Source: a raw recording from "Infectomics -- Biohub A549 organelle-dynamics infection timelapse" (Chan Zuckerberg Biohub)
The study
Live A549 human lung adenocarcinoma cells carrying fluorescent reporters are filmed on a light-sheet and label-free microscope (Mantis), with and without flavivirus, to record organelle and reporter dynamics. With this marker there are 4 uninfected fields (well A4) and 16 Zika fields (MOI 5, well B4). Fields of one well may overlap.

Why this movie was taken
It is one of the uninfected control fields; no virus or vehicle was added. Left panel, fluorescence: green = G3BP1, a cytosolic protein that gathers in stress granules; magenta = pAL17, a viral infection reporter. From general knowledge, not the record, such sensors are anchored in the endoplasmic reticulum and move into the nucleus once cut by the viral protease. Right panel: label-free phase of the same field, one plane. 67 frames, 30 min apart, from 3 to 36 h after the other wells were infected (taking the archive's time as the first frame); 0.227 µm per pixel. Fluorescence is a projection that may miss part of the cells' depth, shown at gamma 0.7 with fixed contrast; bright parts can saturate. Bleaching, drift and focus are uncorrected. The field was not chosen for any event.

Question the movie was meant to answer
Without virus, how do the cells, the G3BP1 signal and the infection reporter look and behave over this period, as a baseline for the infected wells?

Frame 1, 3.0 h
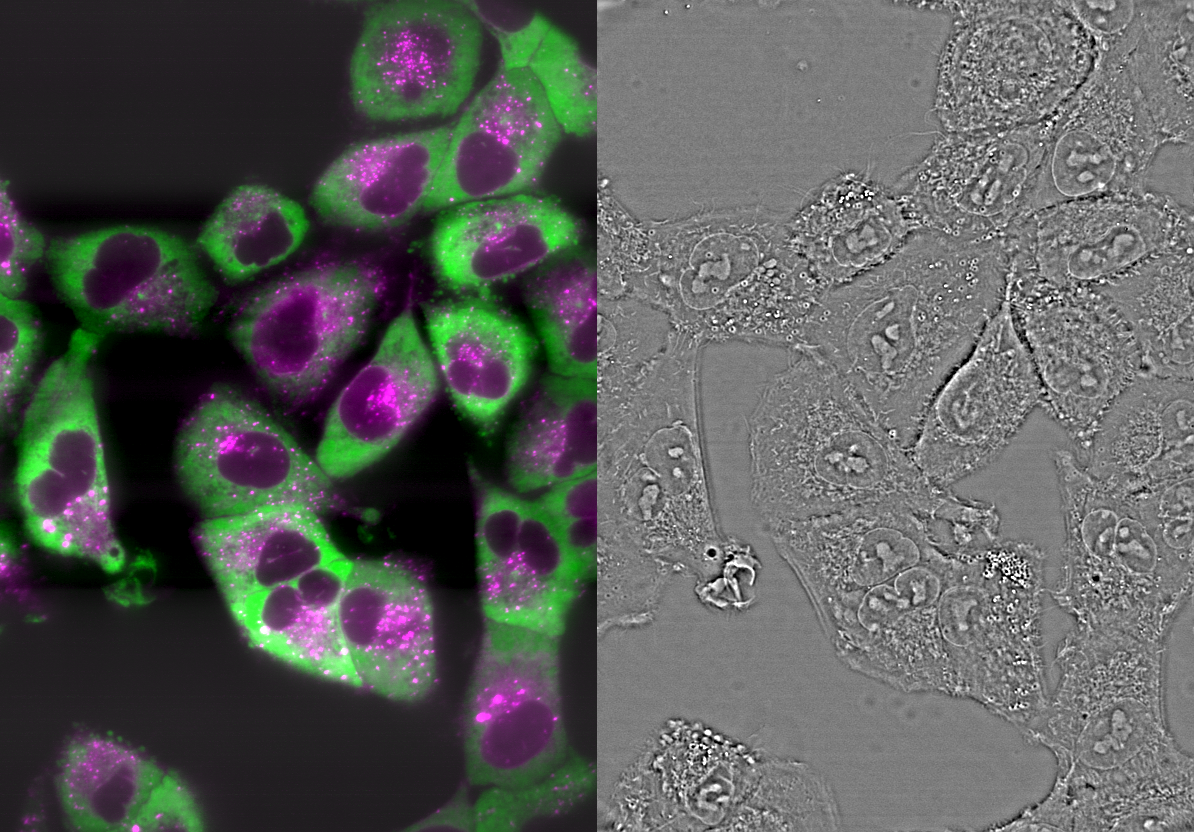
These uninfected A549 lung epithelial cells are spread in a loose, subconfluent sheet, with cell-free gaps they can still move or divide into. G3BP1 is an RNA-binding protein that normally stays dispersed in the cytosol; when stress stalls translation, it condenses with untranslated mRNA into stress granules. The pAL17 sensor should stay outside the nucleus until a viral protease cuts it, as a related ER-anchored dengue sensor does (PMC9640912). With no protease here, the movie probes how much both readouts vary through growth, division and imaging alone.

The cells look unstressed at the start. G3BP1 fills the cytoplasm smoothly, is excluded from the nuclei and forms no clear granules, though its level differs widely between neighbours, probably through uneven reporter expression. pAL17 marks two pools: a fine cytoplasmic mesh with a nuclear rim, as expected of the ER and nuclear envelope, and much brighter puncta clustered beside the nucleus. The puncta may be Golgi or lysosomal reporter, which this marker alone cannot settle. The nuclei carry only a faint pAL17 haze, a baseline that may include out-of-focus light and should not be read as cleavage. Phase shows intact nuclear outlines and prominent nucleoli, consistent with active ribosome production in interphase. Several nuclei are lobed, and some cells seem to hold more than one, so irregular nuclei already exist without virus.

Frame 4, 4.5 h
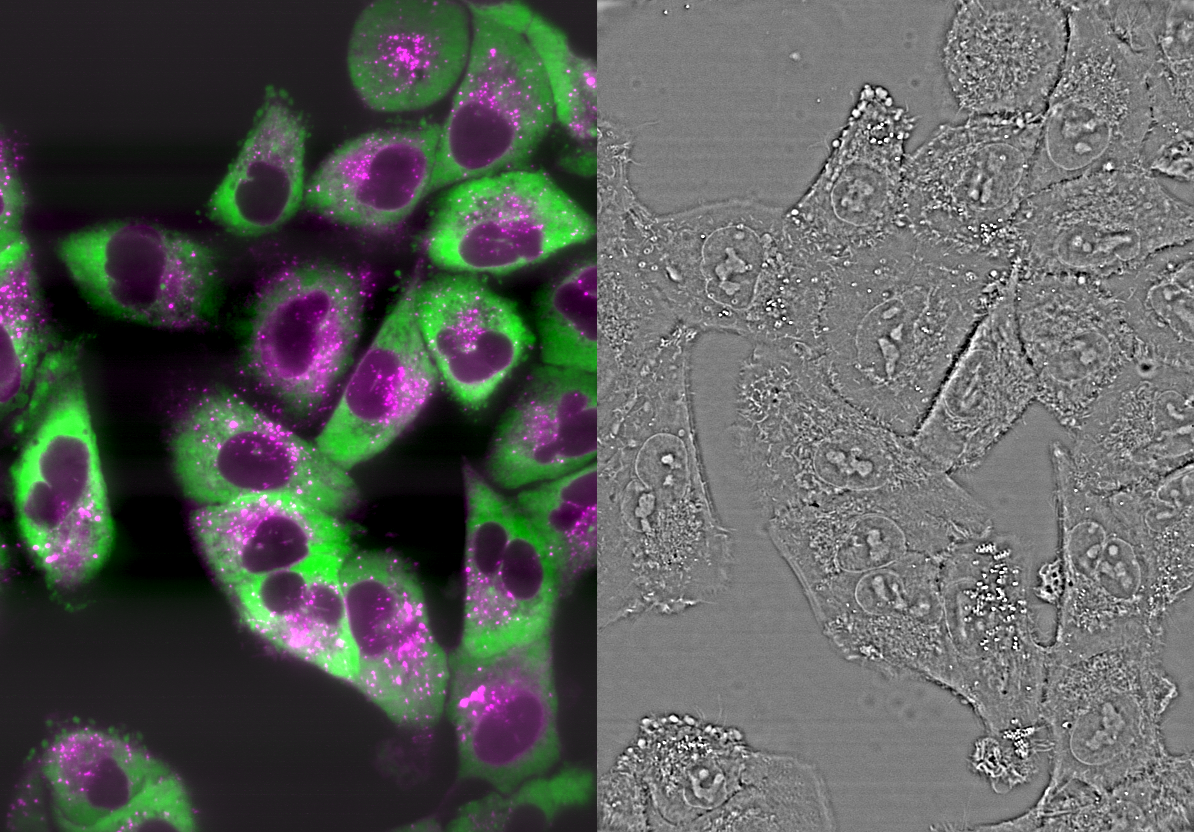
The sheet is remodelling through motility and vesicle traffic, with no sign of stress. The small cell bordering the upper gap goes from compact to elongated, pushing a protrusion into free space. One cell of the central trio stretches toward the cell below. Its phase-dense granules, probably vesicles or lipid droplets, are clustered at its upper edge at 3.0 h; by 4.5 h most have streamed down alongside the nucleus and only a few lie at the extending end. pAL17 puncta also move: in the cell above the trio, a cluster on one side of the nucleus spreads to the other within about an hour, a speed that fits microtubule-based transport of endosomes or lysosomes better than a fixed ER pool.

The topmost cell has become rounder and has lost its nuclear outline in phase, and G3BP1 now fills it without a clear nuclear gap. It is probably entering mitosis, with nuclear envelope breakdown letting cytosolic G3BP1 in, though rounding alone could hide the nucleus.

Elsewhere G3BP1 stays diffuse; its dots along cell margins look like blebs or protrusions rather than stress granules. No nucleus gains pAL17.

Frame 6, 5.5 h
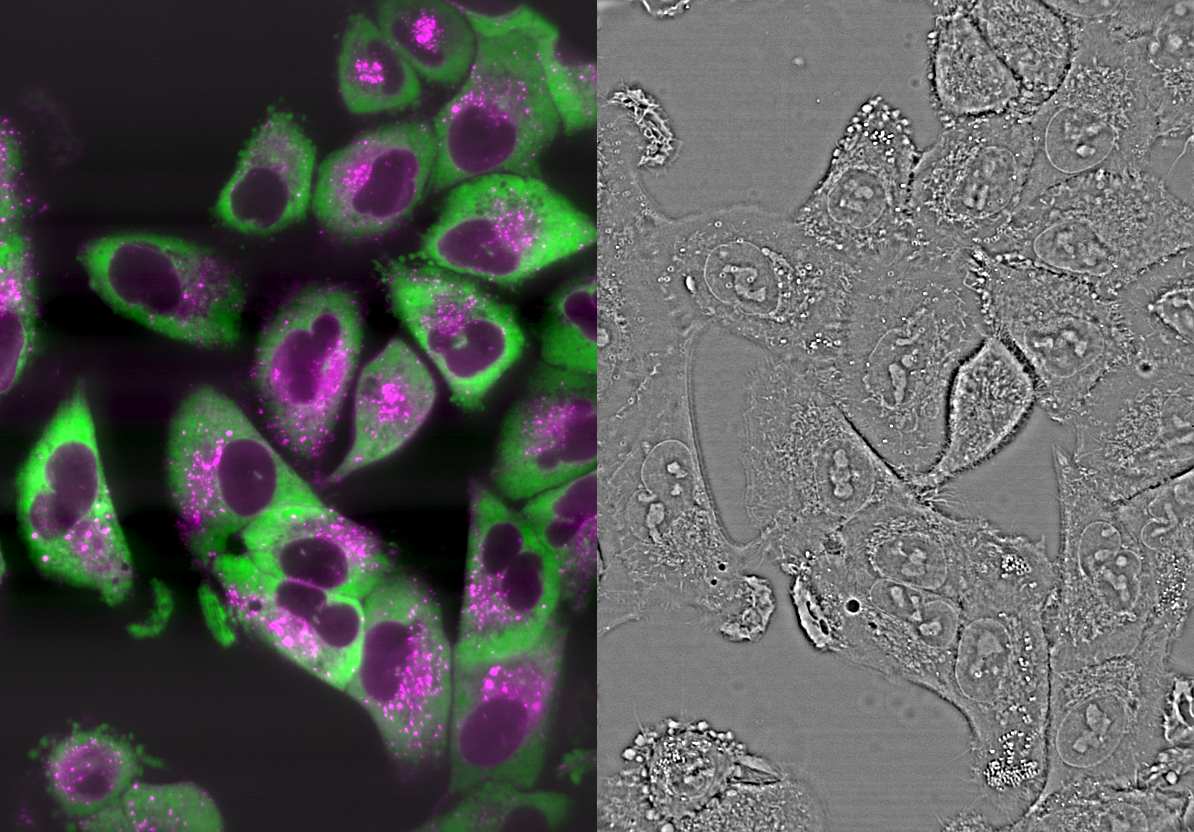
The topmost cell has divided, confirming the earlier reading of mitotic entry. It was tightly rounded at 5.0 h and is now two adjoining daughters. Its pAL17 puncta, scattered through the rounded cell, have regathered into one compact cluster per daughter, as expected if membrane organelles are shared out and then collected around each centrosome. The spindle-shaped central cell may be following: it has pulled in its upper end, become a teardrop with a trailing tail, and lost its clear G3BP1-free nuclear gap. Retraction with the nucleus hidden remains possible.

The left-hand cell and the lower cell of the trio now face each other with curled, phase-dense, G3BP1-containing crescents. These are probably membrane ruffles, with the lamella behind them too thin to show in fluorescence. Nearby G3BP1-free vacuoles could be macropinosomes, fluid engulfed by ruffles.

G3BP1 still forms no convincing stress granules, and no interphase nucleus gains pAL17, so division and ruffling reshape both signals without mimicking infection.

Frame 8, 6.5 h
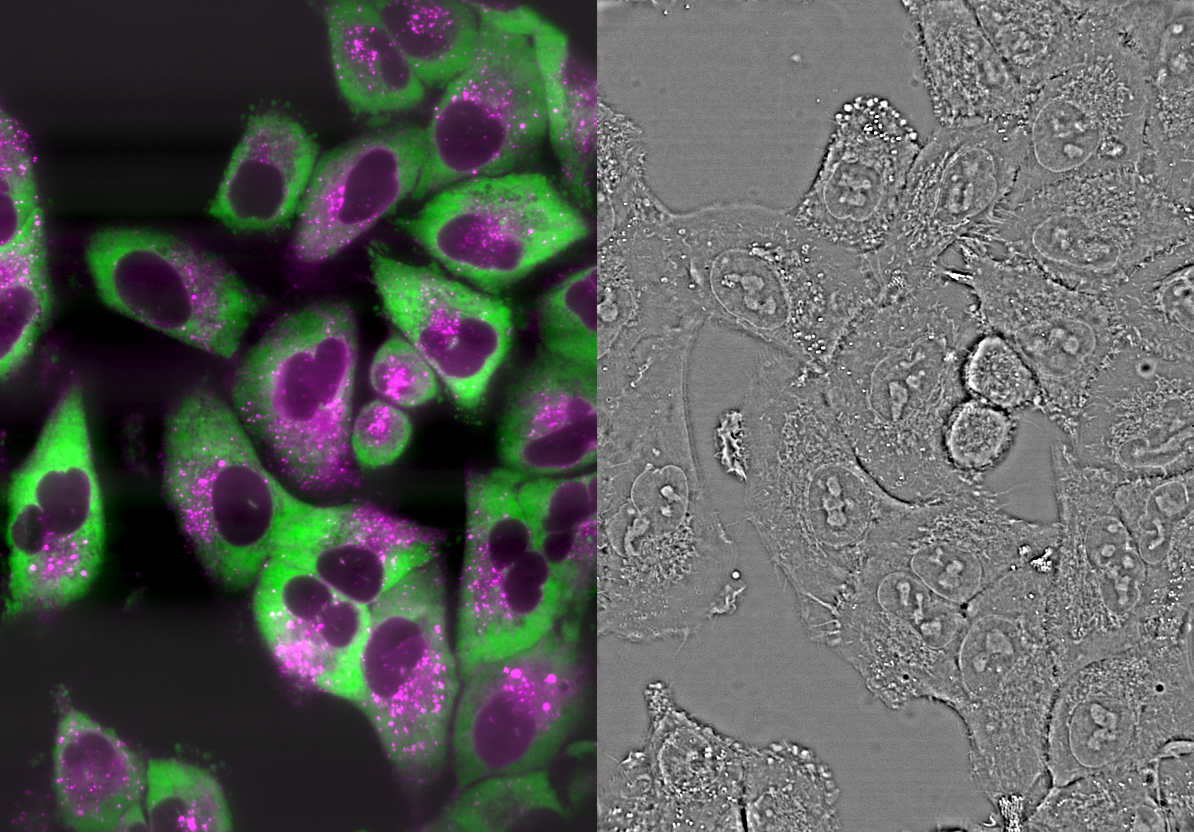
The central spindle-shaped cell has divided, so its retraction was mitotic entry. By 6.0 h it had drawn in its tail and become a sphere with scattered pAL17 puncta; by 6.5 h it is two rounded daughters, each with a regathered cluster. This repeats the first division, suggesting the puncta disperse and recluster with the mitotic microtubules. From loss of the clear nuclear gap to two daughters took about an hour, a pace that argues against mitotic stress.

A cell at the lower-left border probably divides too, partly out of view: it domes up at 6.0 h with G3BP1 throughout and scattered puncta, and by 6.5 h a cleft, a G3BP1-free nucleus and a regathered pAL17 cluster appear.

The earlier daughters near the top are flattening again. G3BP1-free nuclei are now distinct and their puncta are loosening, as expected when rebuilt nuclear envelopes exclude G3BP1 and interphase microtubules spread organelles.

The facing ruffles proved short-lived, shifting by 6.0 h and largely gone from these margins by 6.5 h. The nearby vacuole also disappeared, compatible with macropinosome processing, though it may have left the imaged depth.

Small rods persist inside some nuclei, probably cytoplasm-filled envelope folds. G3BP1 remains diffuse, and no nucleus fills with pAL17.

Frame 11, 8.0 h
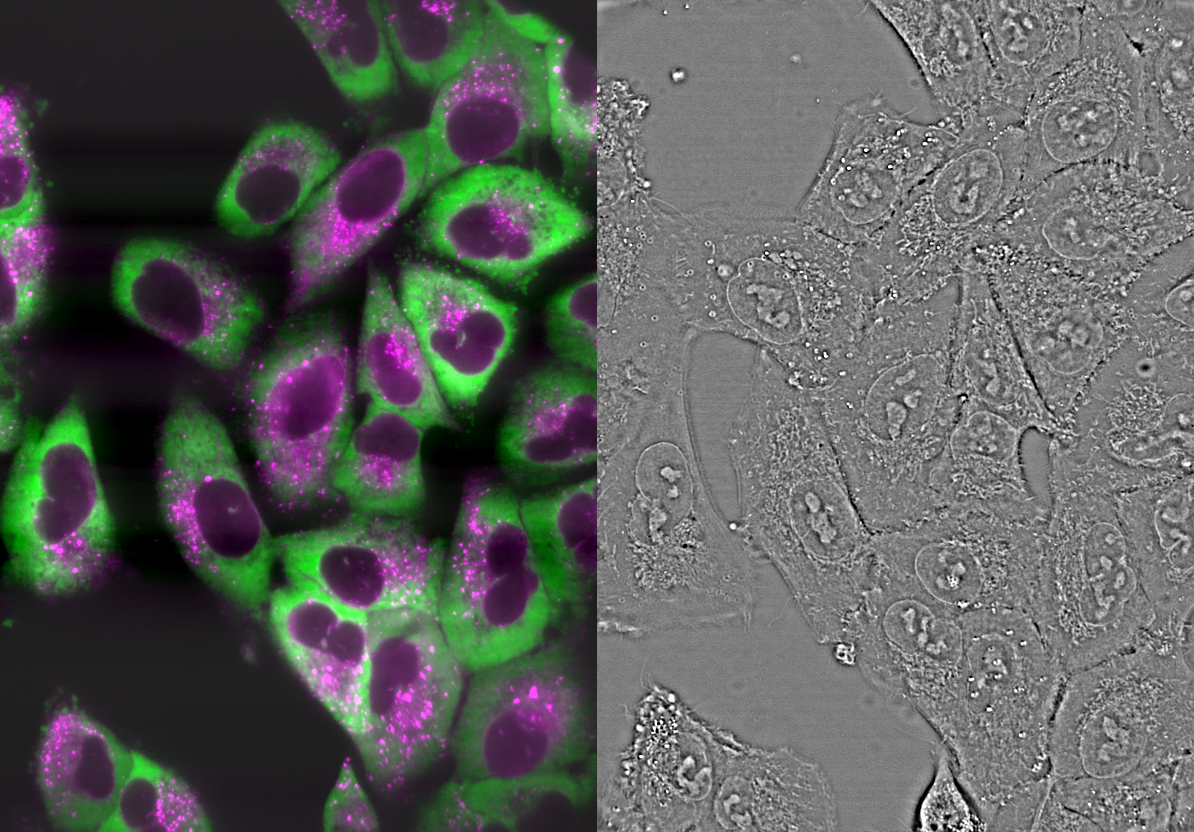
The newest daughters are leaving mitosis quickly. By 7.0 h they have flattened and G3BP1 is again excluded from small nuclei, so nuclear envelopes reformed within about half an hour. By 8.0 h the nuclei have enlarged, probably through import and chromatin decondensation, and the upper daughter has become a narrow wedge. Their spreading has narrowed the neighbouring gap.

In the left-hand cell, apparently separate nuclear lobes become one body with a cleft by 7.5 h. This favours a single folded nucleus over the multiple nuclei suggested earlier, at least in this cell.

The small cell at the upper gap loses its granular margin and spreads smoothly by 8.0 h, while its peripheral G3BP1 dots largely vanish, supporting blebs rather than stress granules.

The nucleus left of the daughters shows more pAL17 haze than most. Its bright rim and surrounding puncta suggest overlying ER or envelope signal, so without virus moderate haze alone cannot indicate cleavage. Stress granules remain absent.

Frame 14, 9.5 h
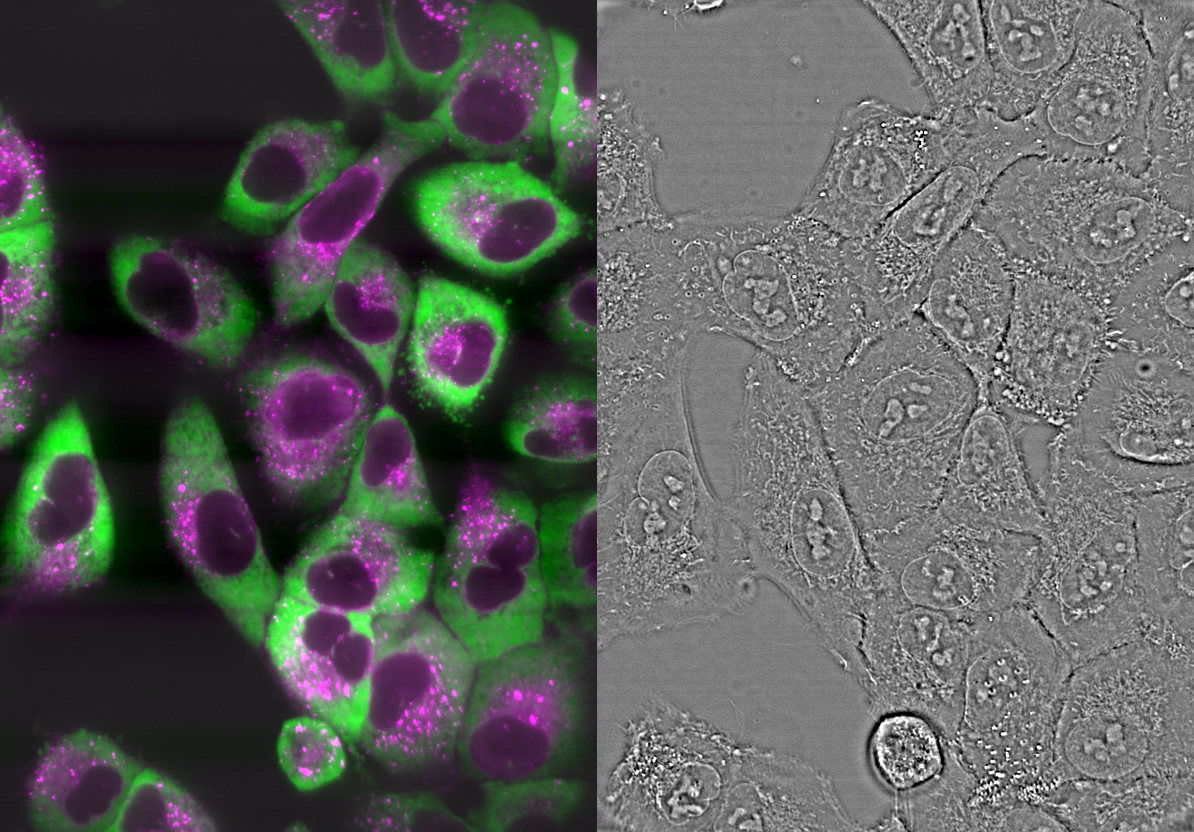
The newest sisters are moving apart, probably as they regain adhesion and front-rear polarity. Broadly touching at 8.0 h, they share only a broad neck by 9.0 h and taper to a thread-like contact by 9.5 h. The thread could be a late cytokinetic bridge or stretched adhesion; only a midbody marker would tell. The upper sister's pAL17 cluster now faces away from its partner, suggesting its centrosome and secretory organelles have reoriented.

Below the lower trio, a tapered cell has entered the gap and rounded by 9.0 h, with scattered puncta and fibres still attached to the substrate. At 9.5 h its centre holds only about 60% as much G3BP1 as its rim, whereas the central sphere that divided earlier was even throughout. Mitotic entry is therefore possible but not shown; partial detachment with a surviving nucleus would look similar.

The bright cell beside the sisters compacts and sheds or extends G3BP1-filled dots along its margin, resembling blebs or retraction remnants. Its pAL17 puncta crowd the nuclear cleft, which could be mistaken for nuclear import. Its upper neighbour's lobed nucleus becomes a smooth oval, again supporting reversible folding. No convincing stress granules or nuclear pAL17 filling appear.

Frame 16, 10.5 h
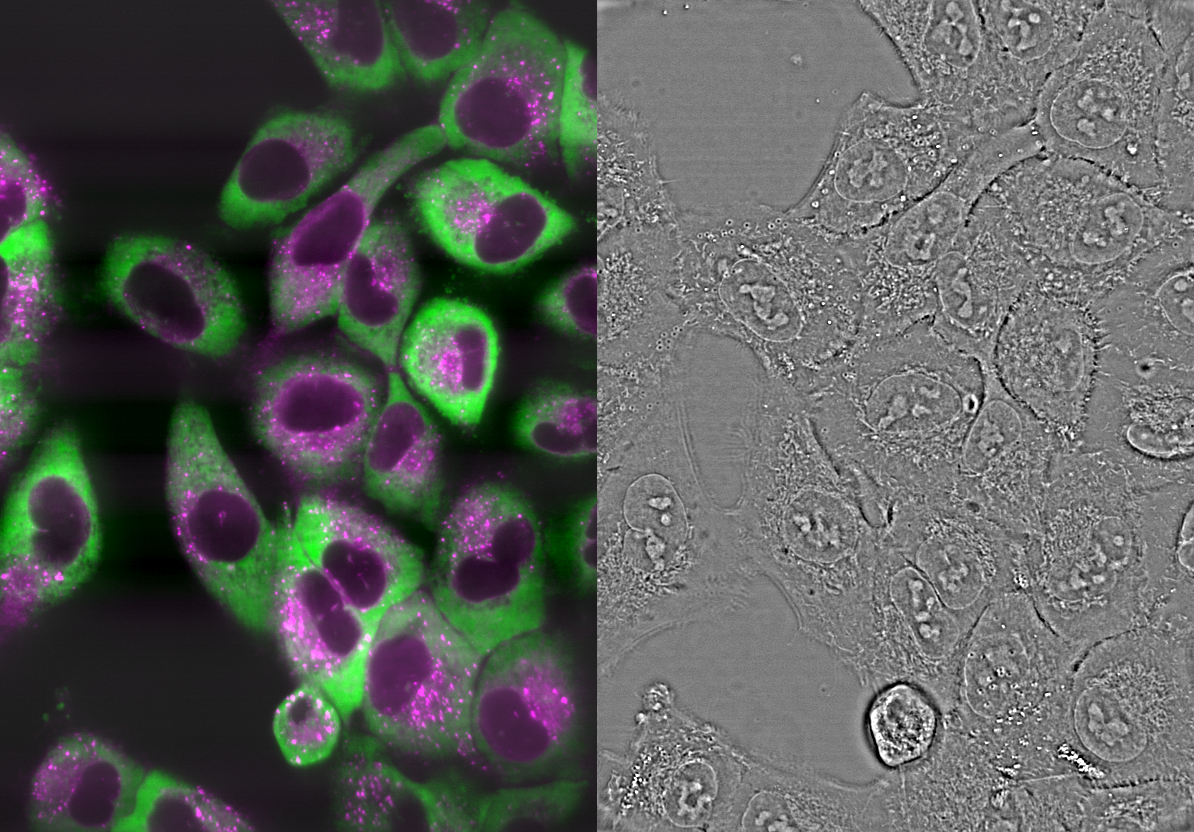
The rounded cell below the lower trio is still single at 10.5 h, at least 1.5 h after rounding, whereas the two earlier mitoses finished sooner. From 10.0 h it also contains a small G3BP1-free space, which could be a nucleus, vacuole or chromosome mass. Mitotic entry is now less certain: delayed division, partial detachment or early damage all remain possible.

The bright cell beside the sisters rounds further at 10.0 h, then regains a pointed end and loses most of its marginal dots by 10.5 h. Its nucleus stays G3BP1-free throughout, so this is transient contraction and blebbing rather than mitosis or stress-granule assembly.

In the spindle-shaped cell left of the trio, pAL17 puncta spread from one side to around the nucleus, probably along microtubules. The lower trio cell's two nuclear lobes merge into one notched outline, again favouring folding. The sisters' narrow contact persists. G3BP1 remains diffuse, and no nucleus fills with pAL17.

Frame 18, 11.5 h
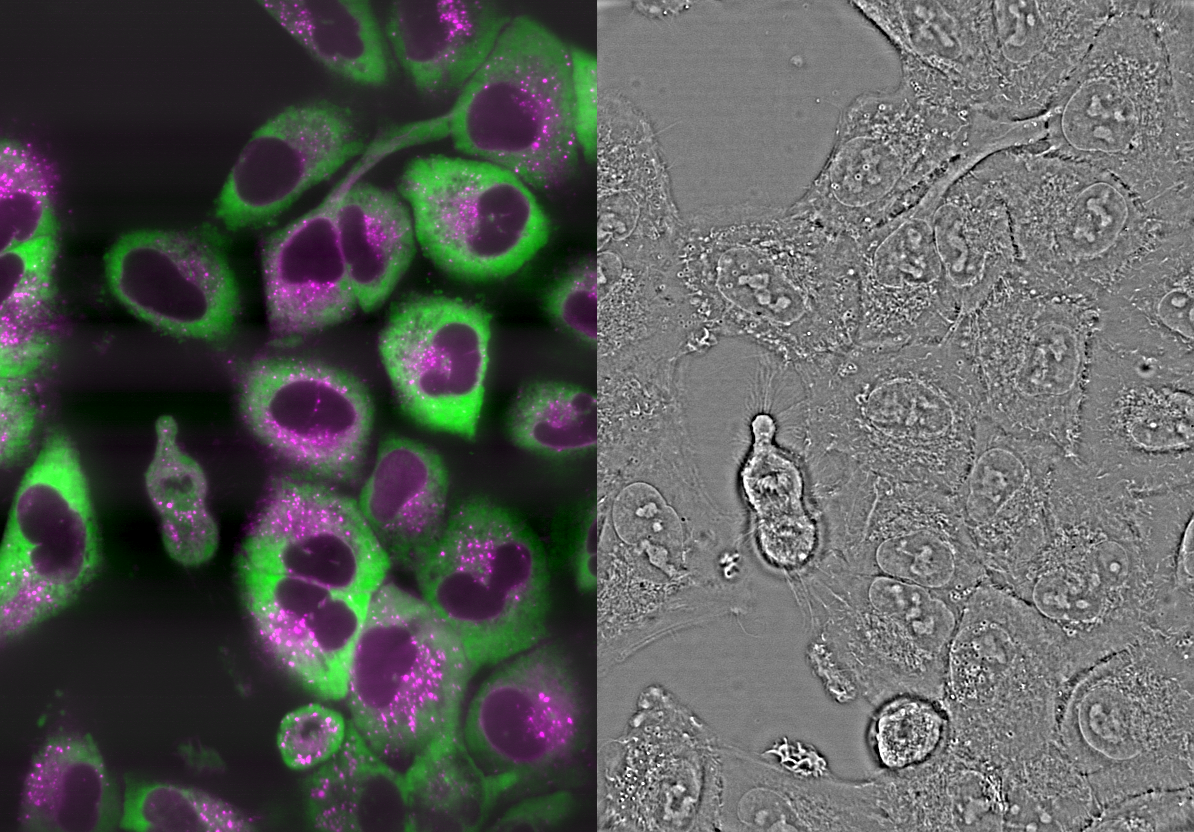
The spindle-shaped cell left of the trio has probably entered mitosis, so its earlier spreading of pAL17 puncta around the nucleus may have been an early sign. Its nuclear envelope probably broke down before it rounded: by 11.0 h, while the cell was still elongated, G3BP1 had entered the nuclear region, puncta had gathered there and the nuclear outline had gone. By 11.5 h it has pulled in, leaving retraction fibres, and has a waist. A G3BP1-poor patch in its upper half may be chromosomes, but the waist could be a cleavage furrow or uneven contraction.

The two sisters have parted. Their thread is stretched at 11.0 h and gone by 11.5 h, after which the lower one becomes oval; abscission or adhesion release would fit. Its nucleus keeps a smooth pAL17 haze above its neighbours', a background to expect without virus.

The round cell below the trio is still undivided after 2.5 h, with a G3BP1-free centre, making mitotic delay or damage more likely than normal division. Stress granules remain absent.

